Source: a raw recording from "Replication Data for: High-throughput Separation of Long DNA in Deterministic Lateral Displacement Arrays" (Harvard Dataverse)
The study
The authors pump purified, dye-stained DNA through PDMS micropillar arrays designed to shift large particles sideways (deterministic lateral displacement), and test how DNA length, concentration and flow speed affect its path. There are no cells or enzymes; transport is passive.

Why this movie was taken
It is one of a pressure series on a mixture of phage T4 DNA (166 kbp, 8 µg/mL) and phage lambda DNA (48.5 kbp, 24 µg/mL) in about 1x TE with Pluronic, filmed at the array inlet or outlet to measure where each DNA lies across the channel. This is the outlet at 1000 mbar; mean gap speed is about 8.6 mm/s (inferred, as the listed value appears to be a typo). Single panel, 10x widefield, Cy5 filter: grey shows YOYO-3-stained lambda DNA only; T4 was filmed separately. Pillars are unstained (pitch about 18 µm, gaps 2.8 µm, row shift 1/50). Sample enters along one side, beside DNA-free buffer; flow runs bottom to top (inferred). 1.6 µm/pixel; 148 consecutive frames, 101.7 ms apart, 0 to 14.96 s, exposure 100 ms. DNA crosses many pillars per frame, so single molecules are blurred and apparent pattern motion may be aliased. Contrast is fixed. Flow start time is unknown.

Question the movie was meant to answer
How is lambda DNA distributed across the array outlet at this pressure, and does that distribution vary during the recording?

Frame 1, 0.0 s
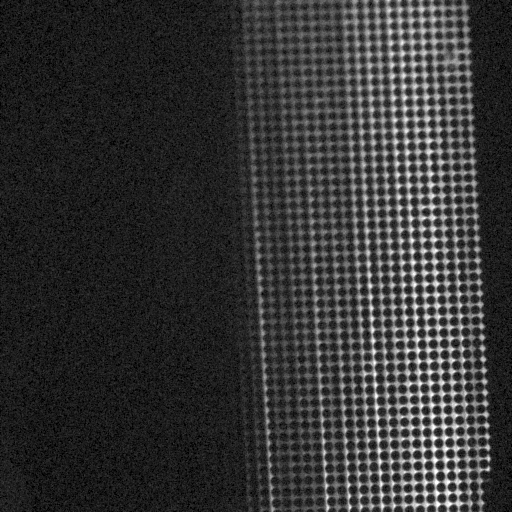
Lambda DNA is being carried passively through a dense array of solid PDMS pillars, and its YOYO-3 signal reports where it is concentrated. At rest, each lambda molecule is a loose coil roughly a micrometre across. In deterministic lateral displacement, small objects follow the fluid as it zigzags through the slightly shifted rows, while larger ones are bumped along the pillar columns. Here the columns lead away from the sample-side wall, where a new outermost column opens downstream, so bumping should carry DNA across the channel. For rigid spheres, this geometry predicts a switch near 0.6 µm. DNA is soft, though: shear in the gaps here, probably thousands per second, should stretch and reorient the coils, and the mixture with unlabelled T4 may let neighbouring molecules interact. The movie asks where lambda exits at 1000 mbar, and how steadily.

Lambda already fills a broad band, so transport was established before filming. The DNA peaks about five columns in from the side wall, thins past the midline and ends fairly sharply some 22 columns out. A companion recording of this outlet shows an array about 30 columns wide, so the DNA-free buffer is only a strip of roughly seven columns; the remaining dark area lies outside the channel. Within the band, lambda is concentrated in narrow lanes along certain pillar columns, including one near the inner edge, separated by poorer columns. Column-following transport would fit, but uneven loading upstream could also produce such lanes. Each exposure averages many passing molecules, so this single frame cannot show individual paths or establish whether the lanes are stable.

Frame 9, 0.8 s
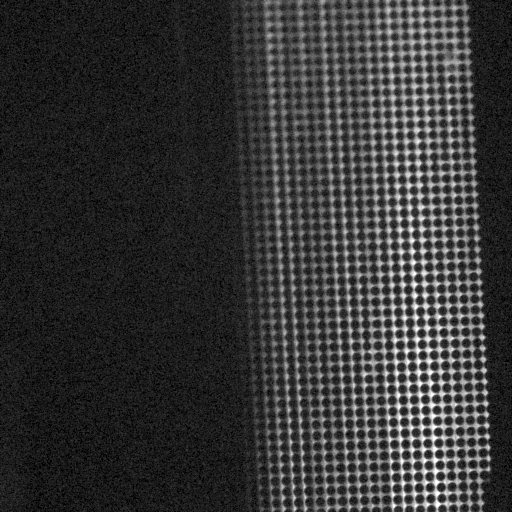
Lambda DNA keeps streaming as the same broad band, but its distribution within the band is unsteady. The lane near the inner edge at the start has given way to a pair of neighbouring lanes further in, while the whole band upstream carries roughly a tenth more signal. Between these moments, lanes appear along different columns and fade within a few exposures, although two mid-band columns host them repeatedly. So the lanes are not permanent features of particular columns, but pillars or upstream paths may favour some. The dense region several columns inside the side wall persists throughout.

Diffusion cannot explain this: lambda should diffuse well under a micrometre in 0.1 s, versus the 18 µm pitch. New DNA replaces the field's contents within about one to three exposures, so fluctuating upstream flow or supply probably sets each pattern. Stretched lambda and T4 could make the solution elastic enough to destabilise flow, but unsteady loading remains possible. Aliasing prevents tracking lanes sideways.

The buffer strip is no longer quite empty: a faint track occupies its upstream part at 0.7 s and continues just ahead in the same column at 0.8 s. That is what one faint object would draw while being carried through, probably a DNA clump or other stray fluorescent material, and it supports the inferred flow direction.

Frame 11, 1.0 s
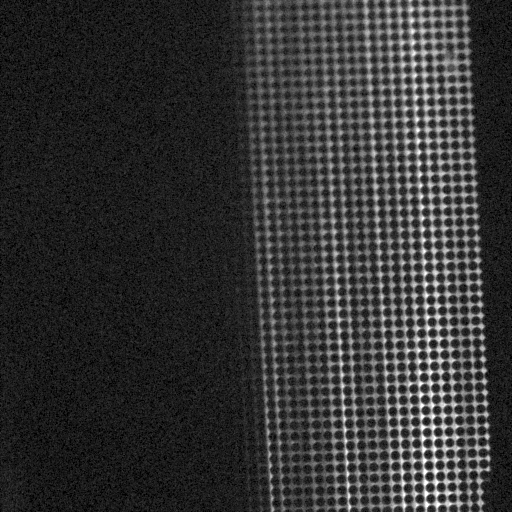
Lambda DNA keeps redistributing within its band between consecutive exposures. The paired lanes near the inner edge have faded by 0.9 s, when DNA concentrates in a strong lane nearer the wall, clearest in the upstream half. By 1.0 s that lane has weakened upstream while DNA is enriched along the same column downstream, and a new upstream lane has formed mid-band. This is what passing DNA-rich stretches of fluid would do: each arrives from upstream and is carried through along its column, instead of DNA migrating sideways here. It favours fluctuations born upstream, but cannot separate elastic flow instability from uneven loading.

The inner boundary has sharpened without moving much: one column near the edge is enriched as a narrow lane, and the column just outside it is poorer. The faint outlying track is no longer detectable, so that stray material was transient. The wallward side remains richest in lambda, so the broad lateral bias outlasts these individual lanes.

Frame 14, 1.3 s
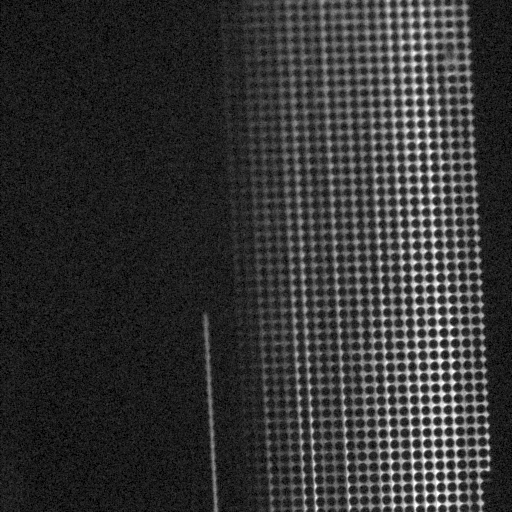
The lambda band keeps being renewed from upstream. By 1.1 s the inner-edge lane of 1.0 s survives only downstream, and by 1.2 s it has washed out, leaving the inner half DNA-poor with a gradual boundary while the wall side stays rich. By 1.3 s two neighbouring lanes have formed in the inner half, strongest upstream, and faint DNA reaches a few columns into the buffer downstream. Supply is thus still fluctuating, although the wallward bias persists.

One bright object also enters the buffer, drawing a streak during a single exposure. No streak lay downstream at 1.2 s, so it most likely came in from upstream, supporting the inferred flow direction. It crossed about 18 rows in under 100 ms, at least 3 mm/s, plausible given slower flow between gaps. Its brightness suggests a DNA clump or other fluorescent particle more than one lambda molecule. Bumping could have placed it there, but a zigzagging object should change column only about every 50 rows, so this short track cannot tell.

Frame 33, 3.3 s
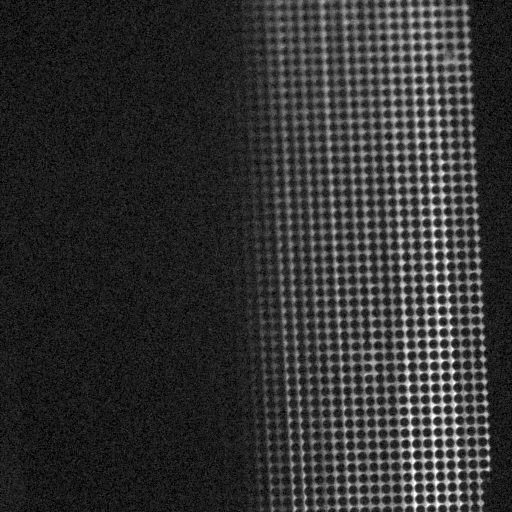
Lambda DNA continues to fluctuate around a lasting lateral bias, without a steady drift. Inner lanes keep forming and disappearing: a strong one at 3.0 s has weakened by 3.3 s, leaving faint neighbouring lanes and a slightly narrower band downstream. The richest region, several columns inside the wall, also wanders by a few columns, while the outermost columns stay poorer.

Flow replaces these molecules faster than the moments compared here, so each pattern reflects newly supplied DNA. Lambda's relaxation time in water is roughly 0.1 s in other work, whereas crossing a row takes only milliseconds. The coils therefore probably cannot recoil fully between pillars, so elastic stress could accumulate and disturb the flow, though uneven loading remains possible.

The bright object of 1.3 s leaves at 1.4 s, its second track starting where the first ended and running out downstream at 5 mm/s or more. Fainter objects cross the buffer in the same two-step way at 1.8–1.9 s, as a pair at 2.4–2.5 s, and at 2.6–2.7 s; none is visible at 3.3 s. Each keeps one column across almost the whole field, about 45 rows. Zigzagging fluid should step sideways about once in 50 rows, so their straight paths suggest bumping.

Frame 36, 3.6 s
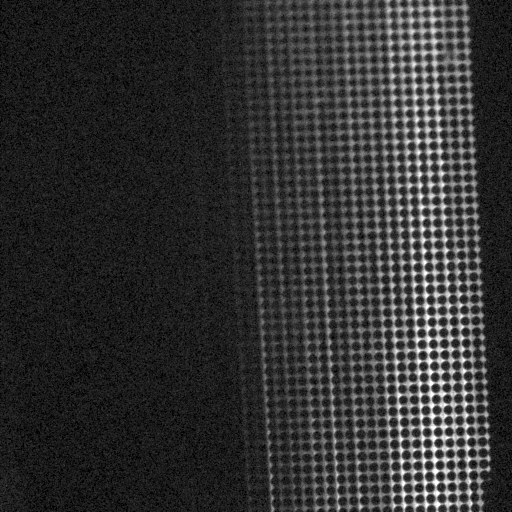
Lambda DNA is now split more strongly between a rich wallward region and a depleted inner half, while the band as a whole reaches slightly further into the buffer. The wallward enrichment has a sharp inner side, clearest upstream at 3.4 s, and by 3.6 s it spans the visible length and has widened inward by a column or two. Meanwhile the paired inner lanes persist at 3.4 s, fade by 3.5 s, and are replaced by two different single-column lanes, one at the inner edge and one mid-band. Both are strongest upstream, as expected for newly arriving DNA. Faint DNA also lies one or two columns outside the edge lane.

The two changes are not one sideways transfer. The inner half empties first, losing nearly a third of its upstream signal between 3.4 and 3.5 s while the wallward region stays level and the total falls; the wallward rise follows at 3.6 s. Wallward and inner DNA have varied almost independently so far, and even neighbouring columns are only weakly linked. That fits columns supplied with separate DNA-rich and DNA-poor stretches better than a shift of the whole sample stream. Concentration alone does not give DNA flux, and the upstream cause remains open.

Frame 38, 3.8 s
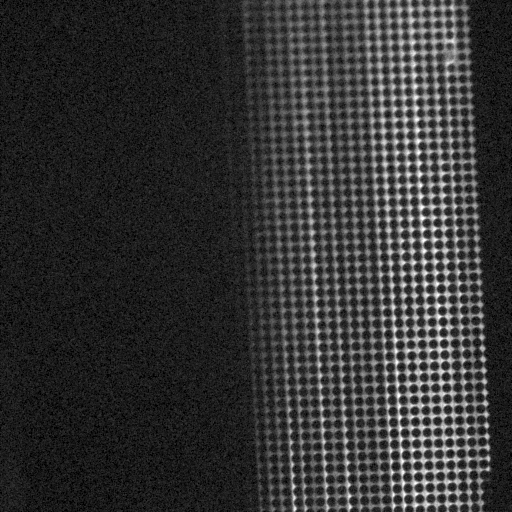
Lambda DNA now refills the inner half of the band while its wallward peak falls, reversing the split seen at 3.6 s. The inner half recovers first, by 3.7 s, when the wallward peak is only slightly less concentrated. By 3.8 s that peak has flattened into a broad rich zone bounded inward by a strong lane, although the outermost columns remain poorer. The recovery again comes in two steps, so supply to separate columns explains it at least as well as DNA moving sideways upstream; neither elastic flow nor uneven loading can be excluded.

The inner-edge lane weakens by 3.7 s and survives only downstream at 3.8 s. New single-column lanes run through the inner half instead: two appear upstream by 3.7 s and extend downstream by 3.8 s, joined by another further out, as expected for newly arriving DNA. The faint DNA outside the edge has disappeared upstream but lingers downstream, which fits washout along the flow.

A small bright patch near the downstream wall stays in place despite the flow. Signal there fills positions where pillars should stand, so it is probably a missing or damaged pillar site, where DNA may also lodge.

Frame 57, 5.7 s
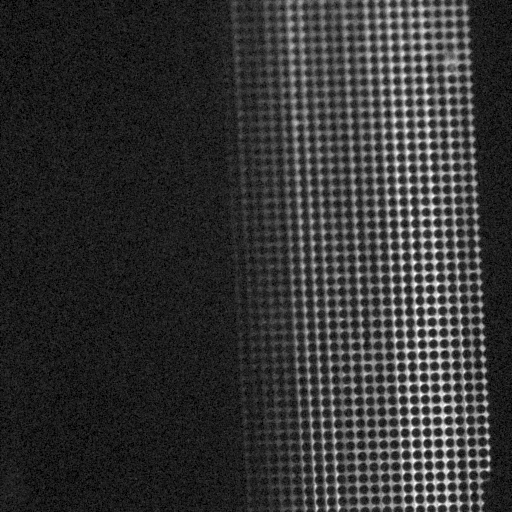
Lambda DNA is still being redistributed across the band, without settling or drifting steadily to one side. Upstream, its wallward maximum concentrates into two very rich columns with a poorer one between them at 4.4 s, then broadens again by 4.7 s. Inner-half lanes also come and go: a strong mid-band lane at 4.1 s, three separate lanes at 4.7 s and a different set by 5.7 s. Flow replaces the visible DNA between these moments, so the lanes cannot be tracked as the same molecules moving sideways.

By 5.7 s, lambda falls toward the buffer in steps: a rich wallward zone, an intermediate region bounded by closely spaced lanes, then a DNA-poor shoulder several columns wide. The shoulder extends beyond the 3.8 s edge while the denser DNA begins further inward upstream, so band width alone is a poor measure of displacement. Occasional outward excursions from an unsteady upstream flow could leave such a shoulder, but a fluctuating sample–buffer boundary could too.

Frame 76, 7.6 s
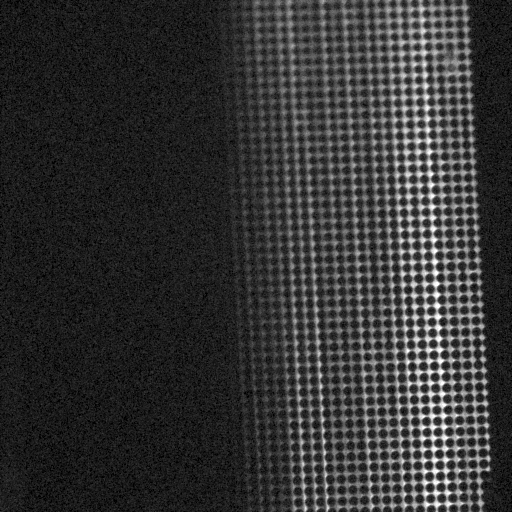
Lambda DNA remains biased toward the wall while its lateral profile keeps being remade. The wallward zone has a sharp inner side at 6.0 s, then broadens. By 7.6 s its peak has narrowed to a few columns, with the outermost columns poorer, and the fall toward the buffer has become more gradual.

Inner lanes still change, but their positions are not random. One mid-band column carries a lane at 6.3, 7.0, 7.3 and 7.6 s and in many exposures between, although the strongest lane lies two columns closer to the wall at 6.7 s. These are the same two columns that hosted lanes repeatedly in the first second. Something therefore favours certain paths without fixing them: upstream loading, or slight differences among the pillars.

Two bright objects, probably DNA clumps or other fluorescent material, cross the buffer strip. Each enters from upstream, at 5.9 and 6.6 s, and leaves downstream one exposure later along the same column, the second track beginning where the first ended. Both cover about 30 rows in the first exposure, so they move at 5 mm/s or faster. Neither changes column, and they run one column apart, which could reflect similar bumping or a shared upstream release.

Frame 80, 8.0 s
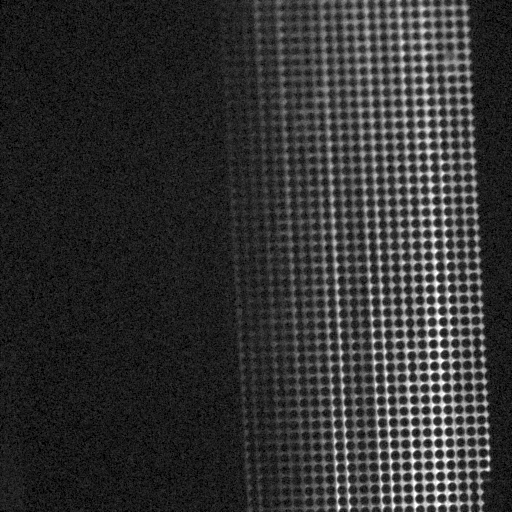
Lambda DNA is leaving the inner half of the band while its outer limit barely moves. The wallward peak weakens at 7.7 s and flattens by 7.8 s, when lambda is spread more evenly and new lanes run closer to the buffer. By 7.9 s the wallward region is enriched again. At 8.0 s it is broader than at 7.6 s, bounded inward by a sharp lane, with another strong lane (doubled upstream) further in. The DNA-poor shoulder beyond is deepest upstream and fuller downstream, as expected while older fluid washes out.

A faint lane stays near the same outermost column throughout. A rigid sideways shift of the sample stream would have moved this edge too. Wallward and inner columns have so far varied almost independently, so separate changes in what each column receives fit better than one sideways transfer. Elastic flow or uneven loading upstream could cause either.

The mid-band lane that recurred until 7.6 s fades at 7.7 s, and the strong lane at 8.0 s lies one or two columns closer to the wall, including the other column favoured earlier. The preference for certain columns therefore persists while individual lanes do not.

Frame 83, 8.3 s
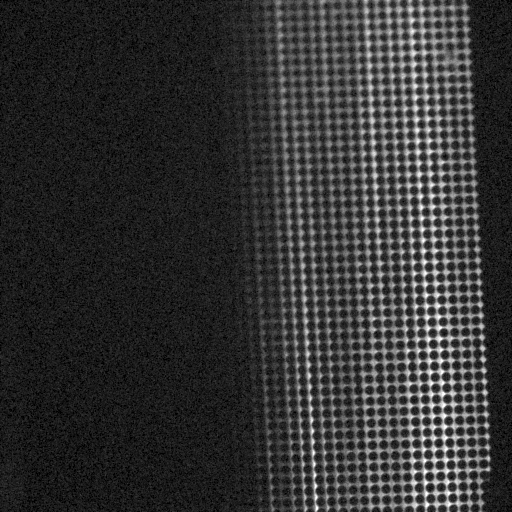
Lambda DNA is spreading back into the inner half of the band even as the band's outer limit draws in, so its fall toward the buffer steepens. By 8.1 s the faint outermost lane survives only downstream, and by 8.2 s it has almost gone. A new lane closer to the buffer enters upstream at 8.1 s and spans most of the field at 8.2 s, as expected for a DNA-rich stream carried in by the flow. By 8.3 s the strongest upstream inner lane lies two or three columns nearer the buffer than at 8.0 s, while the faint limit there has retreated by about one column. The wallward zone loses its sharp inner side and grades into the refilled region.

The stable outer edge noted at 8.0 s was therefore short-lived. Still, edge and interior move in opposite directions, which a rigid shift of the sample stream cannot produce. Columns receiving DNA-rich and DNA-poor stretches independently would look like this, whether uneven loading or elastic flow upstream creates them.

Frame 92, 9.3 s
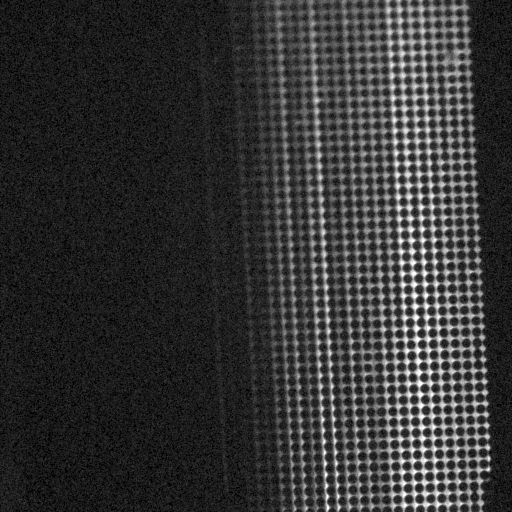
Lambda DNA keeps being redistributed inside a band whose wallward bias survives. An inner lane recurs within about one column of its 8.3 s position until 9.0 s, paired with a neighbour from 8.8 s. That far outlasts the flow's replacement of these molecules, so upstream conditions can deliver DNA repeatedly to nearly the same path. By 9.2 s this lane has given way to one on either side, and by 9.3 s a strong pair lies slightly closer to the wall. Meanwhile the wallward region regains a sharp inner side by 9.2 s. Elastic flow and uneven loading both remain possible causes.

One object, probably a DNA clump, crosses the buffer in two abutting tracks at 8.5 and 8.7 s, the first upstream of the second, as the inferred flow direction requires. The first spans more than 30 rows, roughly 6 mm/s. The path keeps to one column, and so have all the earlier objects that could be followed across the field. A zigzagging object should step sideways about once in 50 rows, so a whole set of straight 45-row paths makes bumping the better reading. Much fainter outlying lanes at 9.3 s suggest further sparse leakage.

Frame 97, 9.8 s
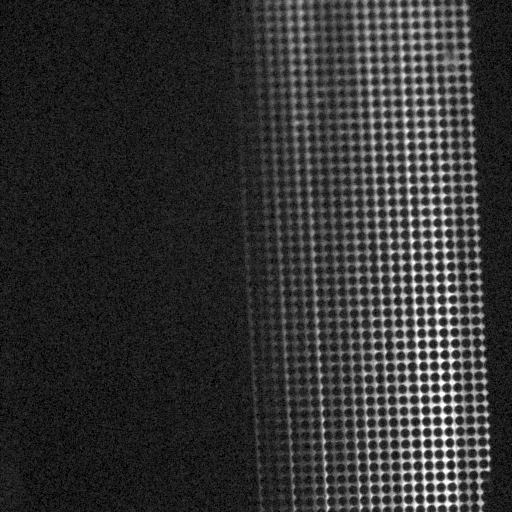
Lambda DNA has again been redistributed within the band, this time toward the wall. The inner half first refills, with several neighbouring lanes by 9.6 s and a strong pair at 9.7 s. By 9.8 s its upstream part is depleted while DNA gathers in a wallward peak two or three columns closer to the wall than at 9.3 s. DNA-richer fluid still occupies the inner half downstream, as expected if this change is being carried in by the flow.

Depletion leaves three sharp single-column lanes, roughly three columns apart, the outermost marking the band's edge. DNA can therefore stay laterally confined while its surroundings empty, but the spacing may be chance. Elastic flow and uneven loading both remain possible causes.

A probable DNA clump crosses the buffer at 9.6 s, its track covering most of the field, and a short track in line with it at 9.7 s fits its exit. That implies 7 to 8 mm/s. It keeps to one column only about two columns from the opposite wall, close to the greatest displacement the array allows, as expected for an object bumped all the way along. A fainter streak at 9.5 s followed the same column.

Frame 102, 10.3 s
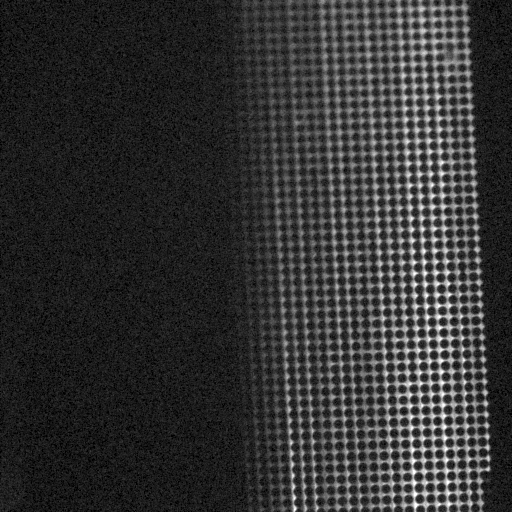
Lambda DNA is returning from the wallward peak to a broader spread across the band. At 9.9 and 10.0 s the wallward zone is still rich, then at 10.1 s DNA gathers into one intense lane along its inner side, spanning most of the field. By 10.2 s that lane is fading upstream while persisting downstream, and by 10.3 s it has gone. The peak has flattened and the inner half has refilled, with new lanes strongest upstream, as expected when fresh fluid replaces old.

Inner lanes at 10.1 s lie roughly four columns apart upstream, compared with three at 9.8 s. A changing but regular spacing could come from an organised upstream disturbance, yet columns two to five apart have shown no tendency to brighten together, so chance is the simpler reading. Elastic waves in similar pillar arrays were reported for lambda DNA at 400 µg/mL, about four times its overlap concentration [PMC10893274]. This mixture holds only 32 µg/mL in total, so such waves should not be assumed here, although T4 adds elasticity. The edge lane of 9.8 s has given way to a faint, gradual shoulder, and no clear streak crosses the buffer.

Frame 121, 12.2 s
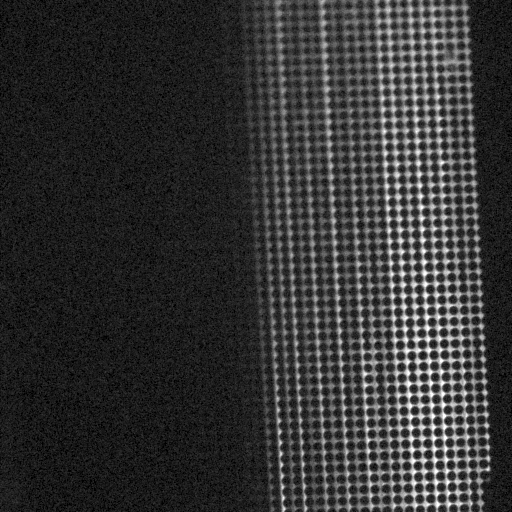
Lambda DNA keeps its wallward bias while new streams reshape the inner half of the band. The wallward zone has a sharp inner side at 10.6 s, concentrates into a few very rich columns by 10.9 s, and is broad again by 12.2 s. The inner half is refilled behind an abrupt edge at 11.2 s, leaves a wide DNA-poor shoulder at 11.9 s, then refills with a steeper edge. Compared with 10.3 s, the outermost strong upstream lane now lies about one column nearer the buffer, while the faint limit there has retreated about two. Such opposed changes again argue against a rigid shift of the sample stream.

Upstream, inner lanes now occupy every second column across much of the inner half; downstream, in older fluid, the main ones are nearer four apart. Several of these columns have carried lanes repeatedly since the start, so the two-column spacing probably reflects favoured columns more than an elastic wave. Uneven loading or small differences among pillars could both favour them.

At 11.2 s a faint object, probably stray DNA, enters the buffer from upstream, crossing about 30 rows in one exposure, at least 5 mm/s, and at 11.3 s it leaves downstream along the same column. A still fainter streak lies one column further out at 10.7 s.

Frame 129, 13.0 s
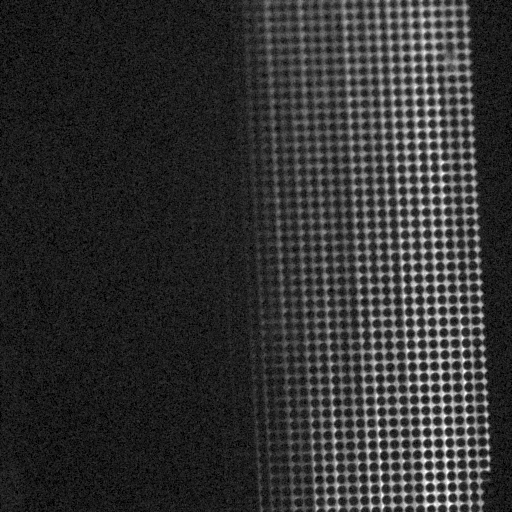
Lambda DNA passes through several lane-dominated states before settling briefly into a smoother profile. At 12.3 s DNA runs in strong, well-separated lanes through a depleted inner half. By 12.6 s it has gathered in a sharp-sided wallward zone, which narrows in places to a few intense columns by 12.7 s while the inner half is DNA-poor. Two strong lanes about four columns apart enter upstream at 12.8 s and have been carried into the downstream part by 12.9 s. By 13.0 s they have weakened, leaving only weak lanes on a broad gradient.

Since the same pillars carry DNA with strong or weak lanes, passage through the array is not enough to make them; variable upstream conditions must contribute. Compared with 12.2 s, the dense DNA upstream now begins about three columns closer to the wall, yet faint DNA reaches about one column further into the buffer. This again argues against a rigid stream shift, and a shoulder could form if the outer columns receive DNA at different times. Elastic flow and uneven loading both remain possible. No clear streak crosses the buffer.

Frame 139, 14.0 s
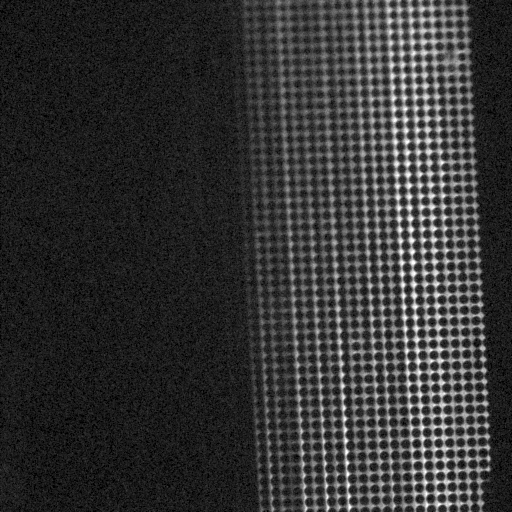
Lambda DNA leaves its brief smooth state and separates again into rich lanes and a concentrated wallward peak. Two adjacent inner lanes form by 13.2 s and still occupy the same columns at 13.3 s. By 13.5 s the main lane runs about two columns nearer the buffer. It thins in mid-field at 13.7 s, with older DNA still downstream and fresh DNA entering that column upstream, then strengthens again from 13.8 s, as expected for a new pulse following the same path. Upstream conditions can thus favour a column beyond the DNA's transit time.

From 13.8 s, DNA concentrates in a strong wallward peak about two columns further from the wall than at 13.0 s. By 14.0 s that peak persists downstream but is already weaker upstream, where DNA has refilled the inner half and the band's outer margin. Downstream, three inner lanes lie two columns apart. Concentration and spreading thus occupy different stretches of the flow, not one profile, so DNA need not be moving between columns. Elastic flow and uneven loading remain possible causes.

A faint streak enters the buffer at 13.8 s and leaves along the same column at 13.9 s, when another appears one column closer to the band. Their columns match those used earlier, suggesting sparse, repeated leakage.

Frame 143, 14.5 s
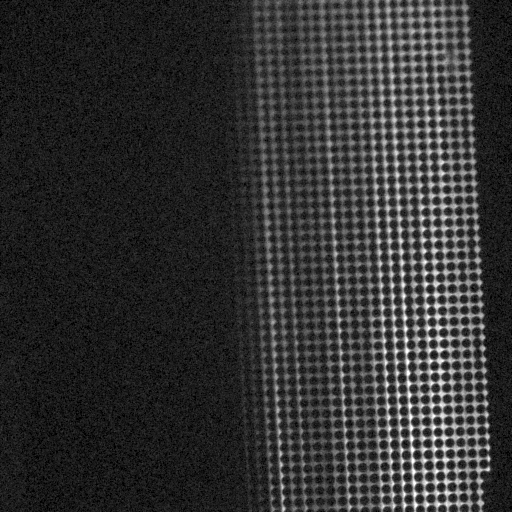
Lambda DNA goes through another concentrate, smooth and re-lane cycle while its wallward bias holds. The wallward peak weakens by 14.1 s as less concentrated DNA replaces it. At 14.2 s a mid-band lane and a strong-sided wallward zone remain upstream, with only a faint gradient toward the buffer. By 14.3 s most inner lanes have weakened.

By 14.5 s distinct lanes have re-formed: one near the band's edge, one mid-band, and several bounding the wallward zone, which now extends about two columns further inward. The mid-band lane follows the same column as a strong lane at 14.0 s, though upstream it had faded in between. That column has carried lanes repeatedly since the first second, so a lasting preference is more likely than chance, whether pillars or loading create it.

Upstream, the dense edge has retreated about one column since 14.0 s, while faint DNA reaches slightly further into the buffer. Columns varying separately fit this better than a rigid shift; elastic flow and uneven loading remain unresolved. No clear streak crosses the buffer.

